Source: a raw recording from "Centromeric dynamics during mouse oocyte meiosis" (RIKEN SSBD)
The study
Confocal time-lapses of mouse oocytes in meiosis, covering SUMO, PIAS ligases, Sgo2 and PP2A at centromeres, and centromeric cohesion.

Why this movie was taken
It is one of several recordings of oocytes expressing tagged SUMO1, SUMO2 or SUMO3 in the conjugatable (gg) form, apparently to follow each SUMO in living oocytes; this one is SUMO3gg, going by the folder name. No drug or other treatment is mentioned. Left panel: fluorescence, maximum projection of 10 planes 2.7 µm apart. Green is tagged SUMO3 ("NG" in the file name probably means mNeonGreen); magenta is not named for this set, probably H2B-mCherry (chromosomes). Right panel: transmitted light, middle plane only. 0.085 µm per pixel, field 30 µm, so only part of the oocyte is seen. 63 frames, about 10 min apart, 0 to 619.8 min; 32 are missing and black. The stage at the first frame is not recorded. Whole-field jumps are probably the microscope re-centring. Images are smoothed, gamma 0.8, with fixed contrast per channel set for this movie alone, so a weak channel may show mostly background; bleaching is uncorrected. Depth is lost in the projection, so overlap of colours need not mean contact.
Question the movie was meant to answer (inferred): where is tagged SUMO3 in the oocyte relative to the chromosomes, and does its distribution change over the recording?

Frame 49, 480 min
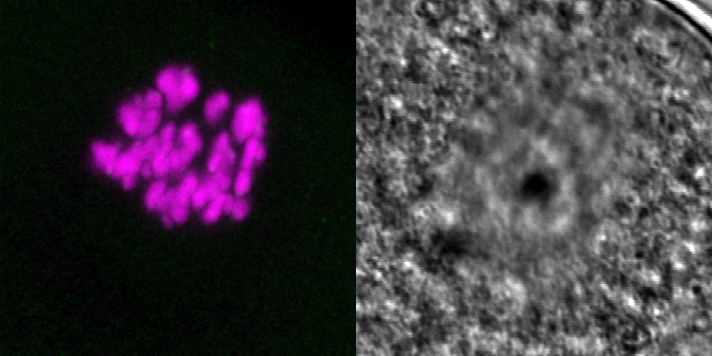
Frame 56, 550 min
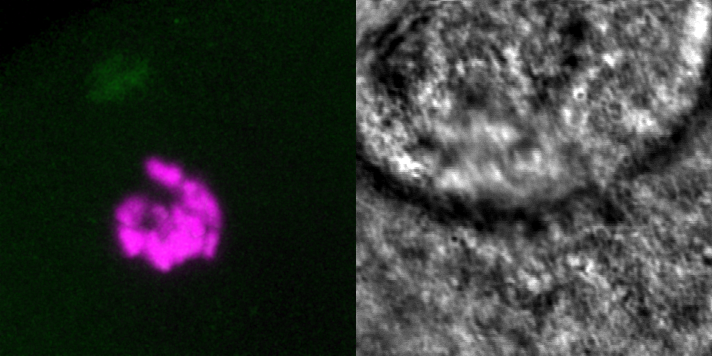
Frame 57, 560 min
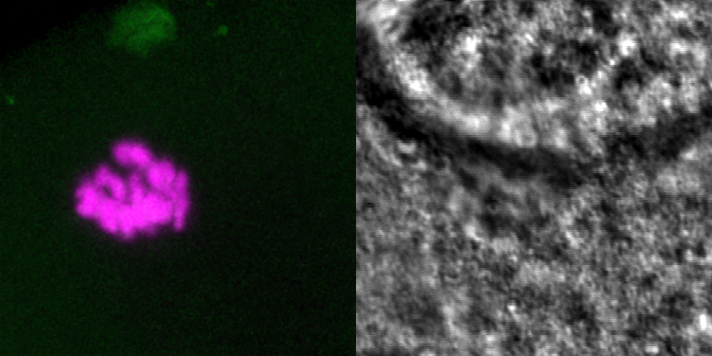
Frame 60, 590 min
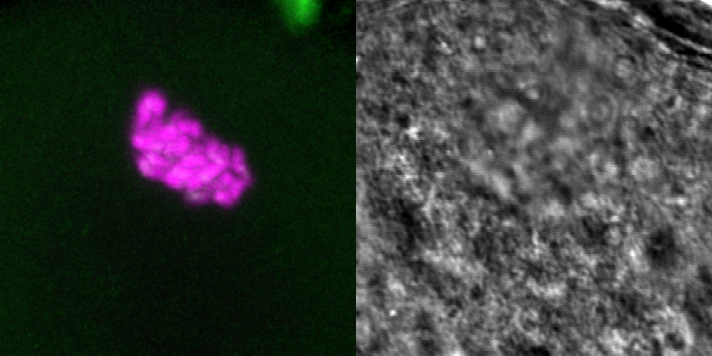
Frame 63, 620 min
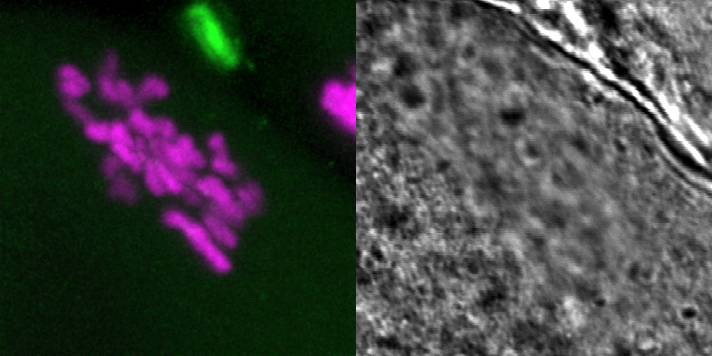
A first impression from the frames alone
SUMO3 returns to chromosomes as discrete foci shortly before anaphase I after hours of absence. Seen: equally bright chromosomes carry no detectable SUMO3 from about 100 to 420 min. Small foci are barely detectable at 450 min, clear at 480-500 min, obscured in a diffuse cover at 550-560 min and resolved as about 15 foci at 590-600 min. Chromatin brightness does not predict them, so bleed-through is unlikely. Established: centromeric cohesion must be protected through meiosis I, and the study concerns Sgo2, PP2A and PIAS. Inference: a timed wave of SUMOylation at or near centromeres may precede homologue separation. Cytoplasmic SUMO3 rises over the same period and the spindle probably nears the surface, so a larger pool or better optics could lift a constant weak signal above detection.

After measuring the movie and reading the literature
SUMO3 rebuilds on chromosomes late in meiosis I
In four of four mouse oocytes, a fluorescent SUMO3 tag that had largely faded from the chromosomes slowly came back late in the first meiotic division, but in two of them no chromosome separation followed within the recording, so the return is not shown to be a signal for separation.

When a mouse oocyte resumes meiosis, tagged SUMO3 disperses from the nucleus and a remnant on the condensing chromosomes fades over hours. The first reader saw it return as spots before the homologues separate and proposed a timed wave near centromeres.

What would be needed to show that wave is missing: a centromere marker, a conjugation-dead SUMO3, and SUMO inhibition in metaphase. And the timing fails in half the oocytes. The late rise occurs in 4 of 4 SUMO3 oocytes, but only L20 and L21 go on to divide; L18 (rise from about 460 to 600 min) and L23 (to 630 min) do not within the recording.

The return itself is seen. In the main oocyte the chromosomal excess is 0.09±0.14 at 270-330 min, 1.7 at 450-470 and 3.1 at 480-500 min, with 13-29 spots at 480-500 min against none in a ring of similar area. Full absence beforehand is seen in this oocyte only; the other three kept a weak signal. Spots do not follow H2B brightness, and H2B rises only 10-15%.

Could a bigger pool or the projection give this? Maximum projection can hide weak chromosomal signal under bright cytoplasm, and that may explain L23 between 190 and 400 min, which I no longer use. Comparing frames with equal surrounding green avoids both problems. L23 then shows 14.4 at 600 min against 3.2-3.6 at 230-270 min; L21 shows 3.4 against 0.8; L18 shows 2.3 against 1.2, and no gain over its earliest frames. The main oocyte has no matched frames, so there a pool effect remains possible. Two of four pass clearly, one weakly, one is untestable.

The signal is not only focal: in L18 and L23 it spreads over whole bivalents, and in the main oocyte some spots sit at bivalent tips, others do not. A single SUMO2 oocyte showed little before anaphase (ratio 0.09-0.10), though its bright cytoplasm could mask a weak signal; a single SUMO1 oocyte rose weakly at matched ring (2.1-2.9 against 1.1-1.3), so the rise is not SUMO3-specific.

The nearest paper opened, PMC11496499, already reports endogenous SUMO-2/3 on chromosomes at pre-MI, MI and AI in fixed mouse oocytes, which argues against a true absence. The source, identified as Ding et al. 2018 but not readable here, concerns the post-anaphase SUMO pathway; the spots at 590-600 min are very probably its result. What may be left as new is the slow pre-anaphase return in living oocytes, and Fig. 1E may show that too. Cause and function are untested.

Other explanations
1. Larger tagged pool (continued translation) at constant affinity: contributes; it can explain the main oocyte by itself, and part of L18, but not L21 or L23 at matched ring. About 15% as main cause overall. 2. Maximum projection: a bright background plane can hide a weak chromosomal signal, so a falling background can create an apparent rise. My earlier use of L23 was exposed to this: from 190 to 400 min its absolute chromosome signal falls (11.8 to 8.3) while the ring falls (8.5 to 3.3), and a simulation with constant bound signal that replaces background reproduces an excess rise. That stretch is withdrawn as evidence. From 400 to 510 min the absolute signal rises 8.3 to 12.4 with the ring falling 3.3 to 2.2, and the matched-ring tests are free of this effect. 3. Shallower spindle or focus: H2B brightens 10-15% in the SUMO3 movies, too little. About 5%. 4. H2B bleed-through: below 2%. 5. Non-covalent binding or an overexpression effect: not excluded. 6. Stress or metaphase delay in L18 and L23: possible, but L20 and L21 divided.

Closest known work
Nearest opened: PMC11496499 (passages): fixed mouse oocytes, endogenous SUMO-2/3 on chromatin after breakdown, on chromosomes at pre-MI, MI and AI, arms at MII. Same location; differs in describing presence at all stages, with no gap and return and no live series. Its presence at pre-MI/MI also speaks against a true absence of endogenous SUMO-2/3. PMC12436617 (passages): cites Ding 2018 for cohesin maintenance after anaphase I; no metaphase time course. PMC4616058 (passages): SENP3 knockdown lowers SUMO-2/3 conjugates in mouse oocytes. PMC6679583 (passages): live GFP-SUMO in C. elegans oocytes rises after anaphase onset on mid-bivalent structures. PMC6138424 (passages): worm ring complexes under competing SUMO conjugation and deconjugation. PMC8629431 (opened): no SUMO. PMC3322456: not in the open collection. Left as possibly new: only the slow pre-anaphase return in living oocytes.

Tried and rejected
In/out ratios of gamma-encoded values replaced by linearised excess. Ratios at low ring are inflated by black clipping (up to 58% zero pixels in main at 60 min, 20-46% in L23 at 340-510 min); with offsets of 3-25 added, L23 and L21 still rise, main at 80 v 500 min is less secure. L23's fall-in-ring argument between 190 and 400 min withdrawn as a projection effect. Frames with global dimming (L23 27; L18 27, 48; L21 35) were left out of a check, but a check still included most of them. Centromere assignment by position undecided. SUMO1 rings and threads off the chromosomes at 140-300 min left aside. SUMO2 after anaphase is weakly measured because the field moved. SUMO2 before anaphase has a high ring, so the projection could hide a weak signal there: its negative is not firm. No searches left.

